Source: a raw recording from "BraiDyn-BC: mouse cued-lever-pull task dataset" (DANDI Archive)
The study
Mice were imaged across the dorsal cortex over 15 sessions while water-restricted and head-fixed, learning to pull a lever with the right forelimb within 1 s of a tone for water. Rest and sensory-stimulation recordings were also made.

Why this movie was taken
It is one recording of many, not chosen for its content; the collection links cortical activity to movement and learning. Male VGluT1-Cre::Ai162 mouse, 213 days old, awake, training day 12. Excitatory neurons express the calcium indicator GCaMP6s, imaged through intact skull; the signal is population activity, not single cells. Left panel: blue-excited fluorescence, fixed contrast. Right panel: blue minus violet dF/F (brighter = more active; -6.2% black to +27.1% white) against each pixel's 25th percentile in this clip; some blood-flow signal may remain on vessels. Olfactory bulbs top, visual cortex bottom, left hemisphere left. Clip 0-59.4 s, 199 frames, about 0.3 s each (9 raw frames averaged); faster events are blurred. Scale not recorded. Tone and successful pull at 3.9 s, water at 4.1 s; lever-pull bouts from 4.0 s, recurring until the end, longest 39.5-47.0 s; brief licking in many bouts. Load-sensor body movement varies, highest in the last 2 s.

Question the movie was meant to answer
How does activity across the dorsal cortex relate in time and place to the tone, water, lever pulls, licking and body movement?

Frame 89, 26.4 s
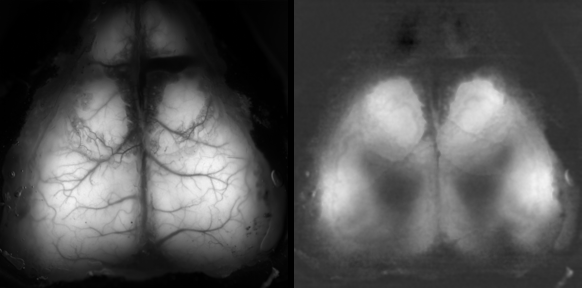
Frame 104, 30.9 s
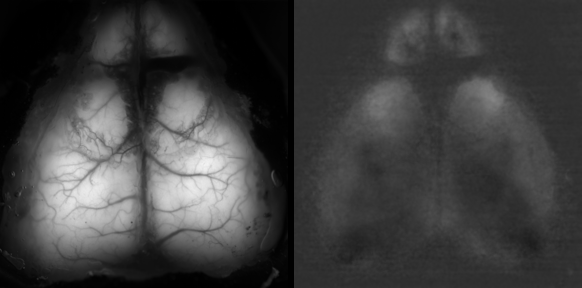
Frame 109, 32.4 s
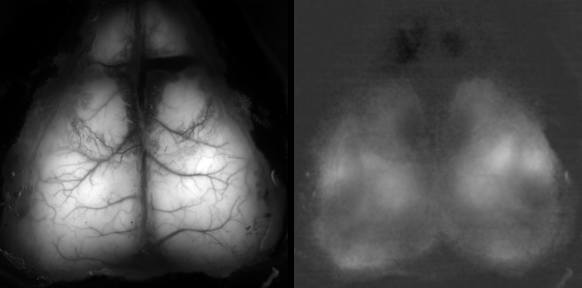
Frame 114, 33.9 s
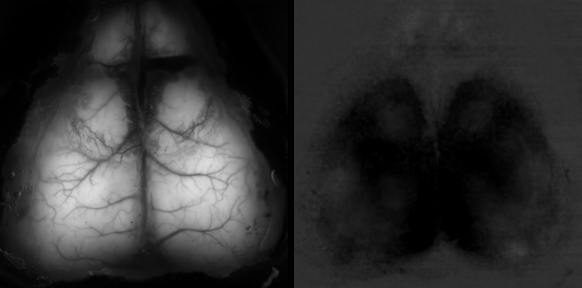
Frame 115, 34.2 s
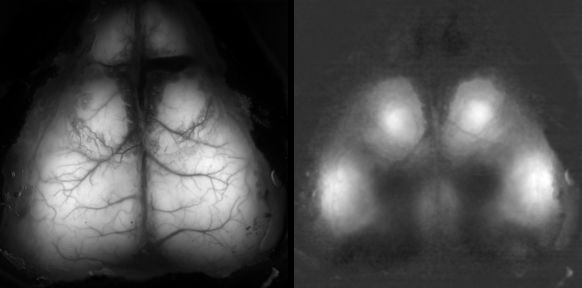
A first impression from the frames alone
Shape of the frontal burst may tell whether a lick follows: broad anterolateral with licking, compact medial without. Frames: at 26.4 s the burst fills anterolateral frontal cortex and joins the barrel fields through a lateral band; licks follow at 26.6 s. At 34.2 s, with a pull but no lick, frontal activity is a compact round focus on each side and the lateral bridge is weak, although the barrel fields are equally bright. At 40.5 s, also without a lick, activity is weighted medially. The notes describe the 12.3 s burst, followed by licks at 12.5 s, as anterolateral with the face band. Established: in mice anterolateral motor cortex is tied to tongue and jaw, and more medial frontal cortex to whisker and other movements. Inference: these similar bursts may be different motor programmes, separable before tongue contact.

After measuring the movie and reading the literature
Frontal burst shape does not reliably foretell licking
Brief bursts of frontal brain activity really do come in different shapes in this mouse, but shape did not reliably show whether a lick follows: on another day both of its large bursts just before licks had the compact shape thought to mean 'no lick', and the broad shape also appeared without recorded licks.

Tests that came out against the claim, or could not be run, come first. On day 8 the same mouse made three lick-leading frontal bursts; two of three, the largest, are compact rather than anterolateral, and a template built from the main movie calls both 'unlicked'. At rest, with no licks detected, nine of ten of its scored bursts fall on the 'licked' side, one barely. Tongue, jaw and whisker video and faster frames, which the claim needs, were not available.

What is seen is real. The bursts are large, bilateral and brief, covering frontal motor cortex, barrel fields and often retrosplenial cortex. At 12.3 s the frontal part is anterolateral; at 34.2 s it is a compact spot on each side; at 40.5 s it is medial with retrosplenial activity. Blue-only images agree. But the 26.4 s burst is nearly even across frontal cortex, its lateral band is barely stronger than at 34.2 s relative to the frontal rise (0.67 against 0.64), and it resembles the unlicked 48.9 s burst more than the licked 12.3 s one.

In the main movie the trend favours the reader. Six hand-picked bursts separate six of six when left out, and the shape index gives AUC 0.69-0.93 with three or four licked bursts, p 0.07-0.40; one labelling gave p 0.033 uncorrected. Yet bursts at 20.4 and 48.9 s look 'licked' with no lick for 0.9 and 1.5 s. Across four other task movies the AUC is 0.40-0.64. Discs in other mice were placed by eye, so the same-mouse counterexamples weigh most.

One result cuts the other way: the lateral-band part of the claim gives AUC 0.70-0.75, p 0.01-0.03, over five task movies at the lowest threshold. It fades to 0.57-0.60 for larger bursts, is uncorrected, and comes from frames that can contain the lick.

Averaging matters. Each frame pools 0.3 s; the 12.3 and 26.4 s frames include the first contact, and the frame before the 12.5 s lick is medial. One burst may pass through both shapes. Only 1 of 12 main-movie licks has a large frontal rise in the last wholly earlier frame.

The cause is untested. Movement is plausible, since some anterolateral bursts accompany longer pulls and more body movement, and licks and paw movements are known to correlate with pulls. Aberrant events cannot be excluded at this frame rate. Anterolateral involvement in licking is known. For this mouse's three clips and three others, shape as a forecast of licking is not supported.

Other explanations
(a) Movement size or type. For: AL bursts at 12.3 and 50.1 s are in 2 s bins with high body movement (1.9, 2.0) and longer pulls, compact ones in 0.3, 0.7, 0.5. Against: AL f164 is in a 0.2 bin and f184 in 0.7. Untested; about 45%. (b) Chance selection of few bursts: about 35%. (c) Weak real lick link, perhaps in the lateral face band. For: lateral/frontal rise, all five task movies, threshold 6: AUC 0.70-0.75, p 0.01-0.03, 17 licked v 16-24 unlicked. Against: 0.65-0.67, p 0.13-0.18 at threshold 8; 0.57-0.60, p 0.47-0.72 at 10; without the main movie p 0.06-0.11 at threshold 6; uncorrected for many tests; frames overlap tongue contact, so this may be licking itself rather than a forecast. About 12%. (d) Tongue or jaw movement missing the sensor: would excuse AL bursts at rest, f69 and f164, but not compact bursts before licks on day 8. (e) Interictal-like events: f115 goes -3.5 to 22.5 to 9.4% in single frames, bilateral, as in PMC5604087; the source denies such events in its animals (Fig. S2, not seen) and 0.3 s frames cannot decide. About 15%, not exclusive of the others. (f) Correction or display artefact: about 3%.

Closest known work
Nearest: PMC8285666 (opened, passages): wide-field calcium imaging and recordings, with ALM and tongue-jaw cortex tied to licking and distinct from whisker motor cortex; same regional logic, but cued delayed licking, trial-averaged, movements tracked. Nothing established is left as new here beyond an unconfirmed single-burst rule. PMC10255067 (opened, passages): spontaneous licks and forelimb pulls in ALM/RFA; electrophysiology, no map shape. PMC9671502 (opened, passages): wide-field decoding of self-initiated pulls, licks and paw movements; says paw movement and licking correlate highly with pulls. PMC5604087 (opened, passages): brief bilateral epileptiform events in some GCaMP6 lines; rival only. PMC6859494 (abstract only): tongue-jaw motor cortex in licking.

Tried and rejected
Correction artefact and measured whole-field shift of the averaged start and end images (none; single-frame motion was not measured). Three burst labellings, thresholds 6-12, disc shifts of 5-6 px (main AUC 0.67-0.92, all task 0.44-0.53), disc-free template. The strictest labelling of my first draft (no lick within 1.3 s) dropped f121 and f136, the reader's own example, as 'unlicked'; a check restores them, and the main-movie trend is then 0.69-0.93, still with 3-4 licked bursts. In the last frame wholly before contact AL exceeds medial in 6 of 12 main licks and 8 of 16 on day 8. Clips are 59 s excerpts; 0.3 s averaging merges pre-contact with contact, and per-pixel 25th-percentile baselines can shift the index, which is why increments were used. Averaging could create apparent shape differences by mixing phases of one moving burst (f41 medial, then f42 anterolateral). No correction for the number of tests.

